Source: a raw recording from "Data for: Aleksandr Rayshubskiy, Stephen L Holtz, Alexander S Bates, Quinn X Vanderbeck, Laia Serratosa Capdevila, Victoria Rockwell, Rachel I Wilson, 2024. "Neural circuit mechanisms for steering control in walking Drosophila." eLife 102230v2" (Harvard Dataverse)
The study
The paper concerns neural circuits for steering in walking Drosophila. This part of the deposit is two-photon imaging of the central complex: 177 trials of 60.5 s from four experimental and four control flies.

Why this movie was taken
It is one routine trial, not chosen for its content. The collection apparently tests how activating P-EN1 neurons affects E-PG compass neurons; controls lack the P-EN1 driver. Inferred from labels: GCaMP6f in E-PG neurons, ATP-gated channel P2X2 in P-EN1 neurons, living fly tethered on a ball. Top: green is channel 1 (inferred GCaMP6f), magenta the red detector (source unknown). Bottom: green dF/F of the same field, black-red-yellow-white for 0 to 1.0; F is each pixel's 20th percentile. Inferred pump puffs at 2.7 and 41.6 s; substance (presumably ATP), dose and site unrecorded. 250 frames, 0.2421 s each, each the mean of 3 volumes of 16 planes (nominal step 5 µm), so depths overlap. Smoothed, fixed contrast, no motion correction: brain movement can change dF/F, and dim areas can be noisy. Neuropil unnamed (possibly ellipsoid body, oblique); orientation and scale unknown. Walking not shown.

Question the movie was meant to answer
Does the green signal change in level or position during the trial, where, and is any change related in time to the puffs?

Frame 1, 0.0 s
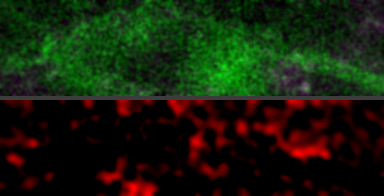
The E-PG neurons are the fly's compass cells. In other work, their arbors divide the ring-shaped ellipsoid body into wedges, and local excitation with broad inhibition sustains one bump of activity that tracks heading. P-EN1 neurons receive E-PG input in the protocerebral bridge and carry turning signals; they project back to the ellipsoid body with an angular offset, so stronger drive on one side pushes the bump around the ring. If P-EN1 cells here carry P2X2, puffed ATP should open this cation channel and depolarize them, and GCaMP6f would report how calcium in the E-PG cells responds: a shift, a rise, a fall or nothing.

The first puff is still 2.7 s away, so this is the unstimulated state. GCaMP6f outlines a curved neuropil around a dimmer core, possibly the ellipsoid body seen obliquely, and is strongest in one broad patch beside that core. That patch need not be the bump, because it shows little rise in dF/F; dense arbors or more indicator could also make it bright. Modest dF/F elevations are scattered, including some over dim tissue where noise is amplified, so no single active sector stands out. E-PG activity is probably low or poorly resolved here.

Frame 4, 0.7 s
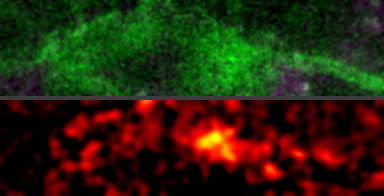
A compact group of E-PG arbors on the inner, upper flank of the bright patch beside the core has become active. Their dF/F is clearly raised by 0.5 s and remains high at 0.7 s, roughly 0.6 to 0.7 at the peak, while the rest of the neuropil changes only weakly and patchily. The puff is still two seconds away, so ATP on P2X2 cannot be the cause. A bump forming or moving into this sector through the fly's own turning signals would fit, since local excitation can recruit neighbouring E-PG cells within a few hundred milliseconds, but walking is not shown.

The brain lies slightly off its usual position, but it did so from the first frame, before these arbors rose. The rise also survives alignment of the tissue, at a mean of about 0.4 over the flank, so calcium rather than movement is its main source. The lower part of the patch stays near zero throughout. The patch, unremarkable at the start, now holds the best candidate for a bump, and the pre-puff baseline is not steady.

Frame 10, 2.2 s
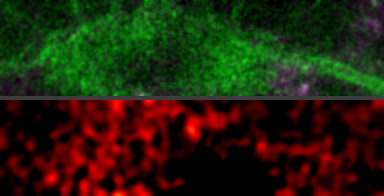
The E-PG arbors on the inner, upper flank of the patch lose their calcium elevation over about a second. The middle of the patch is back near baseline by 1.0 to 1.2 s, while the uppermost arbors hold a mean dF/F of about 0.25 to 0.3 until 1.5 s and fade by 2.2 s. As they fade, the upper arc is diffusely raised to about 0.2, and the opposite limb to nearly that by 2.2 s. A weak bump drifting out of the patch toward the arc and limb would fit, but no compact domain forms there, so this is only a suggestion. GCaMP6f normally decays over a few hundred milliseconds, so the slower fade implies that some firing persisted in the uppermost arbors.

The lower part of the patch falls below its baseline, over a broader area than at 0.7 s and lowest at 1.2 to 1.7 s. Because F is each pixel's 20th percentile, these arbors are near their lowest values of the trial and must be brighter in most other frames. A later rise here would therefore start from an unusually low level, half a second before the first puff.

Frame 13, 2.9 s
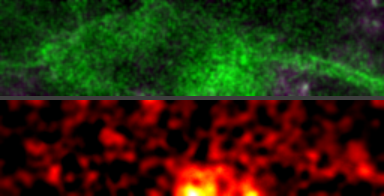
E-PG arbors in the lower part of the patch have abruptly become active. They were at or below baseline at 2.2 and 2.4 s and had recovered to about baseline by 2.7 s. By 2.9 s their dF/F is about 0.6 to 1.0, highest at the lower edge of the field, and GCaMP6f is brighter there too. This is the strongest rise so far, and it appears in the first frame after the inferred puff. In other work, exciting P-EN neurons raises calcium in E-PG cells (PMC5440168), so fast P-EN1 drive to this E-PG sector would fit.

The weak elevation on the opposite limb drops by about half at the same moment and the upper flank stays weak, as expected if the bump moved here and inhibition cleared the rest. A puff can push the brain, but the tissue barely shifts, so movement does not explain the rise. The outgoing process, probably a bundle of E-PG axons, also begins to brighten, which suggests that activity is being sent out of the neuropil. One post-puff frame cannot exclude a spontaneous bump.

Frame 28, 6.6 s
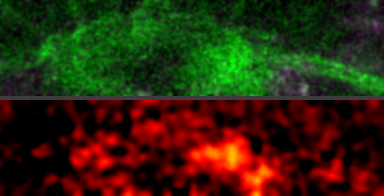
The E-PG arbors in the lower patch stay active for over a second after the inferred puff, and the active domain then climbs the patch. The lower edge holds the highest dF/F, near 1.0, until 4.1 s. By 4.4 s the activity is spread evenly up the patch, weakens to a moderate 0.2 to 0.3 on average by 5.3 s, then surges again at 5.8 s. That surge is centred in the middle and upper patch, and by 6.6 s the lower edge has faded to about a quarter of its peak.

The first phase fits P-EN1 drive to the lowest wedges. The gradual shift of the centre, over about three seconds, looks like a bump moving into neighbouring wedges rather than a second independent event; lingering P-EN1 drive or the fly's own turning could push it. The opposite limb never becomes comparably active.

The outgoing process brightens with the patch, most at 3.6 to 4.4 s, while the tissue hardly moves. Its streaks therefore report calcium in what are probably E-PG axons, carrying this sector's activity onward.

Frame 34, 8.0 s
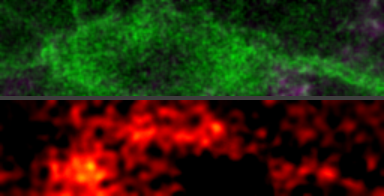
E-PG activity has switched sides: the patch falls silent as the opposite limb becomes active. The middle and upper patch stay strong through 7.5 s, apart from a brief dip at 7.0 s, while the lower edge is already weaker. By 7.8 s patch calcium has dropped sharply, lasting longest in its uppermost arbors, while the opposite limb and the upper arc joining them rise. By 8.0 s the limb reaches about 0.6 to 0.7, and the lower patch is at or below baseline.

This reciprocal exchange is the best evidence yet for a single bump, since broad inhibition should silence the old wedges as new ones win. The upward drift within the patch followed by activity in the arc suggests passage through intermediate wedges. However, the limb was already rising at 7.5 s, before the arc peaked, so a jump, or a bump briefly shared between both sides, remains possible.

The outgoing process falls to baseline with the patch and the tissue does not shift, so this is a real transfer of calcium. Five seconds after the puff, the fly's own turning is a likelier driver than direct ATP action.

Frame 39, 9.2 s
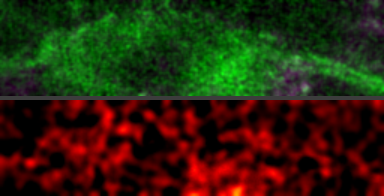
The E-PG activity on the opposite limb does not hold its strength: its calcium nearly halves within two frames, then lingers. At 8.3 s a moderate elevation spans the upper arc and reaches the upper flank of the patch, while the lower patch stays low. By 8.7 to 9.0 s only weak, patchy signal remains, still strongest on the limb. The lower patch then rises at 9.2 s, to about 0.6 at the edge of the field.

A strong bump did not settle on the limb, but the residual limb activity with a quiet patch is what a weakened bump on that side would leave. In other work the amplitude of the E-PG bump varies with the fly's turning speed (PMC5440168), so it may have shrunk without disappearing. The edge rise could be the bump re-entering from wedges below the field; the frames do not trace a return along the arc. The tissue has not shifted, so movement is an unlikely cause, but the rise is one frame old and may not last. Nothing here is time-locked to the puff, now 6.5 s past.

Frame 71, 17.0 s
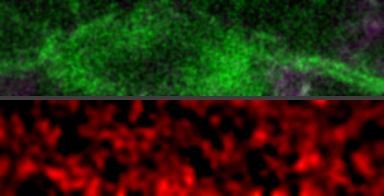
The E-PG arbors of the patch go through another full cycle of silence and activity, with no puff to trigger it. The edge rise at 9.2 s vanishes in the next frame, and for about three seconds most of the patch is at or below baseline, with GCaMP6f visibly dimmer. During that silence the opposite limb becomes active again, peaking at 11.2 to 11.4 s at about two thirds of its level at 8.0 s. This second exchange supports one bump that settles on either side, with inhibition keeping the other quiet.

Patch calcium recovers weakly by 13.1 s and is strong across its lower part at 14.3 s, roughly 0.6 to 0.9. It is still active and more evenly spread up the patch at 15.8 s, then nearly gone by 17.0 s. The outgoing process brightens with it while the tissue hardly moves, so its axons probably share this activity.

This surge comes over 11 s after the puff and reaches about 60% of the average level seen along the lower edge at 3.6 s. Spontaneous activity can therefore drive this sector, but the post-puff rise was larger and faster.

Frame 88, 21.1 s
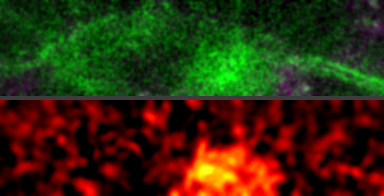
The E-PG arbors of the patch stay mostly quiet for about three seconds, then become strongly active from the lower edge upward. A modest rise at 17.7 to 18.0 s is gone by 18.5 s. A spot at the lower edge at 19.0 s grows into a weak dome at 19.2 s but subsides. At 20.4 s a small spot appears at the lower inner edge, at 20.7 s it is a strong compact domain, and by 21.1 s dF/F is about 0.6 to 0.9 across the lower and middle patch, highest on the side facing the core. GCaMP6f itself is clearly brighter there.

This order fits a bump entering from wedges below the field, with local excitation then recruiting neighbours, though the first steps would lie out of view. The outgoing process brightens with the patch and holds its position, so the calcium rise is real and probably extends into E-PG axons. The opposite limb stays weak throughout, so no handover across the ring is visible. This surge, 18 s after the puff, again shows that the sector can become strongly active without a time-locked stimulus.

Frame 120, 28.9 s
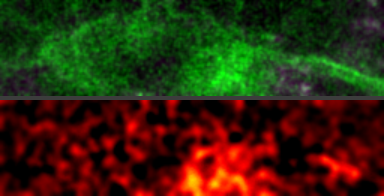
The E-PG arbors of the patch retreat to its lower edge without falling silent, then surge again to one of the trial's strongest levels. After 21.1 s the whole patch stays strong for about a second, dips at 22.6 s and recovers. The middle and upper patch then fade over about two seconds, but the lower edge keeps an average dF/F of 0.3 to 0.45 through 25.8 s. By 26.2 to 26.5 s a compact dome sits at the edge alone. It spreads through the whole patch by 27.0 s, and at 27.7 s the edge has weakened while a broad arc across the middle and upper patch is near 0.9 to 1.0. By 28.9 s activity is moderate and patchy.

Edge first, then upward with the edge declining, this resembles a bump sliding through these wedges rather than only growing in place. The opposite limb stays weak, so no handover shows. The outgoing process rises and dims with the patch, peaking near 27.2 s while the tissue shifts very little, so its axons probably carry the same surge. Twenty-five seconds after the puff, spontaneous heading-related activity is the likelier source.

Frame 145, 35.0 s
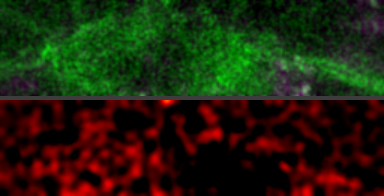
The E-PG arbors of the patch burst twice, then fall silent, all without a puff. By 29.9 s their calcium narrows to the middle and upper patch and the side toward the outgoing process, and by 30.9 s it is almost gone. About a second later the patch is broadly active again, with its strongest calcium at 32.3 s, near 0.7 to 0.9 in the middle patch. It stays strong at 33.0 s, then contracts downward until only a dome at the lower edge remains at 34.3 to 34.7 s. By 35.0 s the patch is at or below baseline.

This downward retreat fits a bump leaving through wedges below the field, the reverse of the entries seen earlier. As the patch goes quiet, the opposite limb rises only diffusely, to perhaps 0.3 to 0.4 in places, and no compact bump forms, so this is weaker evidence for a handover than at 8.0 s. The outgoing process loses its signal in the same frame as the patch, with only a slight shift of the tissue, as expected if its axons stop carrying activity.

With the second puff 6.6 s away, such rapid spontaneous swings mean that a single rise after it would prove little.

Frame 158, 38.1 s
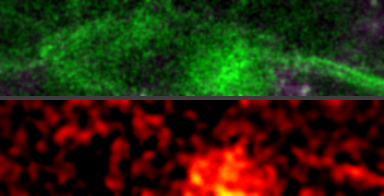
The E-PG arbors of the patch stay near baseline for about two seconds, apart from a brief, weak rise at 36.2 s, then reactivate from the lower edge inward. Calcium is low at 36.4 s and weakly raised at the edge by 37.2 s. By 37.7 s it forms a compact dome there, and by 38.1 s it fills the lower and middle patch, with dF/F about 0.6 to 0.9 and GCaMP6f itself brighter.

This is another clear edge-first sequence, and it strengthens the idea of a bump entering from wedges below the field. The edge stays active as activity spreads, so the active domain is growing rather than simply sliding past, as expected if local excitation recruits neighbouring wedges.

The opposite limb stays patchy and forms no bump, so its diffuse rise at 35.0 s led to no handover. The outgoing process brightens as the dome fills the patch, while the tissue holds still, so its E-PG axons probably join the activity. The second puff is still 3.5 s away, so this sector will approach it from recent spontaneous activity.

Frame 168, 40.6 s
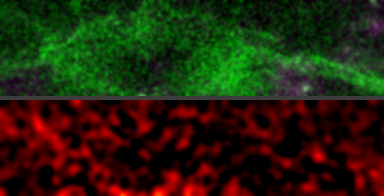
The E-PG arbors of the patch stay active for about two more seconds, then fall silent within roughly half a second. Their dF/F peaks near 0.8 to 0.9 at 38.9 and 39.8 s, with a dip between. By 40.1 s the activity is breaking into a middle band and a spot toward the outgoing process, and by 40.6 s only weak spots remain near the lower edge. Such a drop is compatible with E-PG firing stopping and GCaMP6f decaying, as when a bump leaves or weakens.

The tissue does not shift measurably during these swings, so they reflect calcium. The outgoing process brightens with the patch and is still raised at 40.3 s, when the patch has already weakened. Its dimming by 40.6 s fits signal in E-PG axons ending just after that in the arbors. The opposite limb shows only a diffuse rise and a streak along its margin, not a compact bump, so no handover is clear.

The silence precedes the second puff by a second, so ATP did not cause it. The patch may therefore meet the puff near baseline, where a spontaneous rebound could resemble a response.

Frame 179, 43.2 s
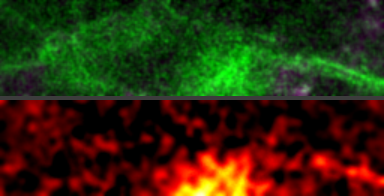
The E-PG arbors at the lower edge of the patch become strongly active just after the second inferred puff. They are near baseline at 41.1 s and slightly raised at 41.3 to 41.5 s, with a tiny edge spot. Calcium rises modestly there by 41.8 s, and by 42.3 s it forms a compact dome whose dF/F reaches the top of the scale, about 1.0 or more. It stays confined to the edge for about a second, then spreads farther up the patch by 43.2 s.

Both puffs are now followed within a second by strong activity pinned to the lowest wedges in view, which strengthens the case for P-EN1 drive shifting the bump there. Unprompted edge-first growth at 37.2 to 38.1 s was weaker and spread within half a second, but a similarly confined edge dome appeared without a puff at 26.2 to 26.5 s, and the edge had begun to rise before ATP could act.

Arbors just above the dome stay at or below baseline until 43.2 s, and the opposite limb stays weak, which fits a local bump with inhibition around it. The outgoing process brightens steadily over the same second with little tissue movement, so its axons probably follow the arbors.

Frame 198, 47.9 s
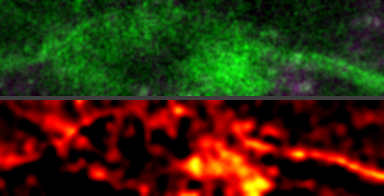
The E-PG arbors of the patch carry the activity that followed the second puff for several seconds, then let it fade gradually. By 43.5 to 44.0 s their calcium spreads from the lower edge into a broad dome across the patch, with dF/F near 0.7 to 0.8. It weakens stepwise through 44.7 and 45.7 s, retreats to the lower edge by 46.7 s, and at 47.1 s only small edge spots remain strong. This decline is much slower than typical GCaMP6f decay, so E-PG firing probably persisted and waned. Lingering P-EN1 drive or the ring's own recurrent excitation could sustain it; edge activity also persisted for seconds from 23 s with no recent puff.

The opposite limb forms no compact bump, so the activity seems to weaken or retreat below the field rather than cross the ring.

At 47.9 s the patch rises again. The brain shifts abruptly upward at this moment, by about 3% of the field's height, and the thin streaks along the outgoing process and the opposite limb's outer margin come largely from that shift. Once the tissue is aligned, the patch still rises to about 0.4 on average, so its arbors are probably reactivating.

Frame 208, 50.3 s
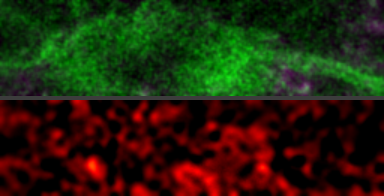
The E-PG arbors of the patch reactivate strongly. Their calcium grows to dF/F near 1.0 at 48.6 s, centred in the middle patch with an arm toward the outgoing process. It dips at 49.1 s, recovers to about 0.8 at 49.6 s, and is still moderate at 49.8 s. By 50.3 s it has collapsed to weak, scattered signal.

The brain is still displaced upward at 48.6 s and slides back over the next second and a half. The bright line along the outgoing process and the streak on the opposite limb's margin are exaggerated by that displacement. The patch surge is not: with the tissue aligned, the middle patch still averages about 0.6 at 48.6 and 49.3 s. The collapse also continues after the tissue has almost returned, so it reflects falling calcium, and the outgoing process loses its signal with it.

The opposite limb gains only a small spot, so the bump seems to weaken or leave the field rather than cross the ring. Peaking seven seconds after the second puff and in the middle rather than the lower edge, this surge resembles the spontaneous ones, though a delayed network effect cannot be excluded.

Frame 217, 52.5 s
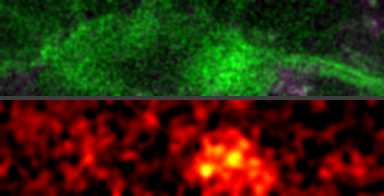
The E-PG arbors of the patch stay quiet for about a second, then reignite as a compact domain. Calcium is near or below baseline at 50.5 and 51.0 s, apart from small spots at the lower edge. At 51.5 s a faint dome appears, strongest at its lower corner facing the core, and that core-facing side still leads at 51.8 s. By 52.0 s the whole dome is active, with dF/F about 0.6 to 0.8 and GCaMP6f itself brighter. At 52.5 s the strongest activity sits slightly higher and the edge has weakened.

The lower and middle patch rise almost together here, with only a slight lead at the lower corner, so entry from wedges below the field is less clear than at 37.2 to 38.1 s. The later upward shift again suggests movement through neighbouring wedges. The tissue holds still and the outgoing process rises only slightly. The opposite limb stays weak and patchy, so no handover is visible.

Ten seconds after the second puff this is probably spontaneous. It lacks the second-long, intense activity confined to the edge that followed both puffs, so it is a poor match for those responses.

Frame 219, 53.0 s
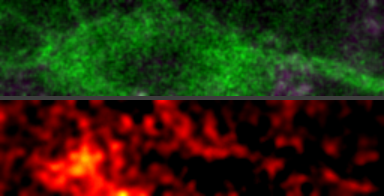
E-PG activity switches sides again: the patch falls silent within half a second as the opposite limb becomes active. At 52.7 s the patch's dF/F has dropped to weak spots of about 0.3 to 0.4 while the limb's lower half is already rising. By 53.0 s the limb holds a compact domain near 0.6 to 0.7, reaching the lower edge of the field, and the lower patch is at or below baseline. GCaMP6f itself brightens in the limb and dims in the patch.

This reciprocal exchange repeats those at 8.0 and 11.2 s and matches the first in strength, so it adds to the case for a single bump. The upper arc rises only slightly, less than at 8.0 s, so the bump probably jumped or passed mostly through wedges below the field.

The tissue does not shift, and the outgoing process dims with the patch rather than brightening with the limb, as expected if its axons come from the patch's own wedges. Eleven seconds after the puff, the fly's own turning is a likelier cause than ATP.

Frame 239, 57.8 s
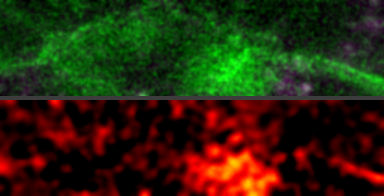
The E-PG arbors of the opposite limb keep a weakening activity for about three seconds before the patch takes over again. The limb's dF/F falls from 0.6 to 0.7 at 53.0 s to about 0.4 at 54.7 s, and by 55.4 s it is diffuse. It then partly regathers at 56.1 to 56.6 s. The patch is at or below baseline at 53.7, 54.7 and 56.1 s, and recovers slightly only around 55 s, when the limb is weak. That alternation suggests two sectors competing through shared inhibition, and this stay outlasts the brief excursion at 8.0 s, strengthening the single-bump reading.

By 57.1 s neither sector dominates, apart from a small spot at the lower edge between patch and core. At 57.6 s calcium returns at the patch's lower edge, and by 57.8 s the patch is active, near 0.7 with GCaMP6f itself brighter, and the limb is close to baseline. The upper arc shows no travelling bump, so the return probably came through wedges below the field.

The outgoing process stays below its baseline during the limb's activity and recovers with the patch, so it follows the patch rather than tissue position. Sixteen seconds after the puff, this exchange is probably spontaneous.

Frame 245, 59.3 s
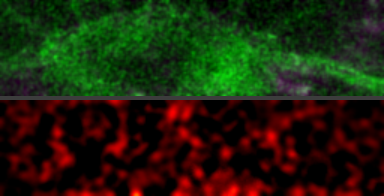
The E-PG arbors of the patch hold their regained activity only briefly, then quieten in two steps. At 58.1 s they form a compact dome with dF/F near 0.6 to 0.7, and the outgoing process is only slightly dimmer than at 57.8 s. By 58.3 s calcium falls to about 0.3. It stays there as a broad, weak domain through 58.8 s, centred higher in the patch, then drops close to baseline by 59.0 s, with a faint rise along the lower edge at 59.3 s.

A loss of firing followed by GCaMP6f decay would fit, with the plateau probably reflecting weak residual drive in the upper wedges. The tissue holds its position through the last drop, so the loss is in calcium, and the outgoing process declines alongside.

The opposite limb stays patchy, so this time silencing the patch brings no visible handover. The bump has probably weakened or left the field. Nearly 18 s after the puff, this resembles the sector's earlier spontaneous swings.

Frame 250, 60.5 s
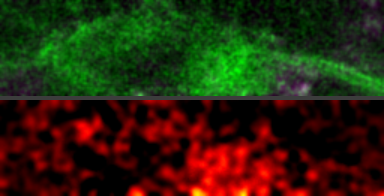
The E-PG arbors of the patch reactivate once more as the trial ends, building up over about a second. Calcium appears along the lower edge and in a narrow column above it at 59.5 s, then widens into a dome by 59.8 to 60.0 s. By 60.3 s the dome spans the lower patch at about 0.4 to 0.6, and it persists at 60.5 s with stronger spots at the edge. Neighbouring wedges were probably recruited around a bump partly below the field. The outgoing process rises slightly with it and the tissue holds still, so this is calcium; the opposite limb has only a small spot on its upper part, so no handover is visible.

Nearly 19 s after the second puff, this is probably spontaneous. Across the trial, E-PG activity changes in level and sometimes in side. Both puffs precede strong activity confined for about a second to the patch's lower edge, which fits P-EN1 drive, but a similar unprompted episode at 26.2 to 26.5 s means this trial alone cannot establish it.

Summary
E-PG compass neurons normally sustain one activity bump through local excitation and broad inhibition, and turning-related P-EN input moves it around the ring. Here their calcium rises and falls repeatedly, mainly in one patch of a curved neuropil that is possibly the ellipsoid body. After a small early rise at 0.5 to 0.7 s, the patch's lower edge becomes strongly active from 2.9 s, just after the first inferred puff. The activity climbs the patch over several seconds and lasts until 7.5 s. The patch surges without a puff around 14.3, 21.1, 27.2, 32.3 and 38.9 s. It is nearly silent at 41.1 s, then the lower edge becomes strongly active by 42.3 s, after the second puff. Further surges come at 48.6, 52.0, 57.8 and 60.3 s. The opposite limb takes over at 8.0 s, more weakly at 11.2 s, and again from 53.0 to 56.6 s while the patch is quiet, as expected of a single bump. The outgoing process, probably E-PG axons, brightens and dims with the patch (correlation about 0.9), so it reports activity. Real tissue displacement is confined mainly to the first second and 47.6 to 49.8 s, and the patch surges there survive alignment.

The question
Yes: E-PG calcium changes clearly in level, chiefly in the patch beside the core, and in position, with the opposite limb taking over three times. A relation to the puffs is likely but not proved. The rise at 2.9 to 3.2 s is the fastest and largest at the patch's lower edge. After both puffs activity stays confined there for about a second (2.9 to 4.1 and 42.3 to 43.2 s), which otherwise happens as strongly only at 26.2 to 26.5 s. The spatial pattern changes more across these two puffs than at most other times. In one trial from each of two other experimental flies, 5 of 9 puffs coincided with a change in that trial's top tenth, against 1 of 13 in two control trials without the P-EN1 driver. This favours P-EN1 drive moving the bump. However, patch activity was already recovering at 2.7 s and slightly raised at 41.3 s, this fly's next trial shows similar confined edge activity with no puff logged, and two puffs are few.

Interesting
Activity often starts at the lower edge of the patch and moves or grows upward (2.9 to 5.8, 20.4 to 21.1, 26.2 to 27.7, 37.2 to 38.1 and 42.3 to 43.5 s), and once retreats the same way (33.0 to 34.7 s). A bump below the field may be entering and leaving. I am fairly sure of the order, less of the cause. Imaging the whole ring would show where it begins.

Patch and limb exchange activity reciprocally, three times, and during 53.0 to 57.8 s they partly alternate. This suggests competition through shared inhibition, with moderate confidence. The bump could jump or travel unseen; faster whole-ring imaging aligned with heading, and silencing candidate inhibitory ring neurons, would test this.

Patch activity sometimes collapses with no compact bump elsewhere (17.0, 35.0, 40.6 and 50.3 s). The outgoing process falls too, with the tissue almost still, so calcium loss is likely; whether the bump weakens or leaves the field is unknown. Ball tracking with whole-ring imaging would separate these.

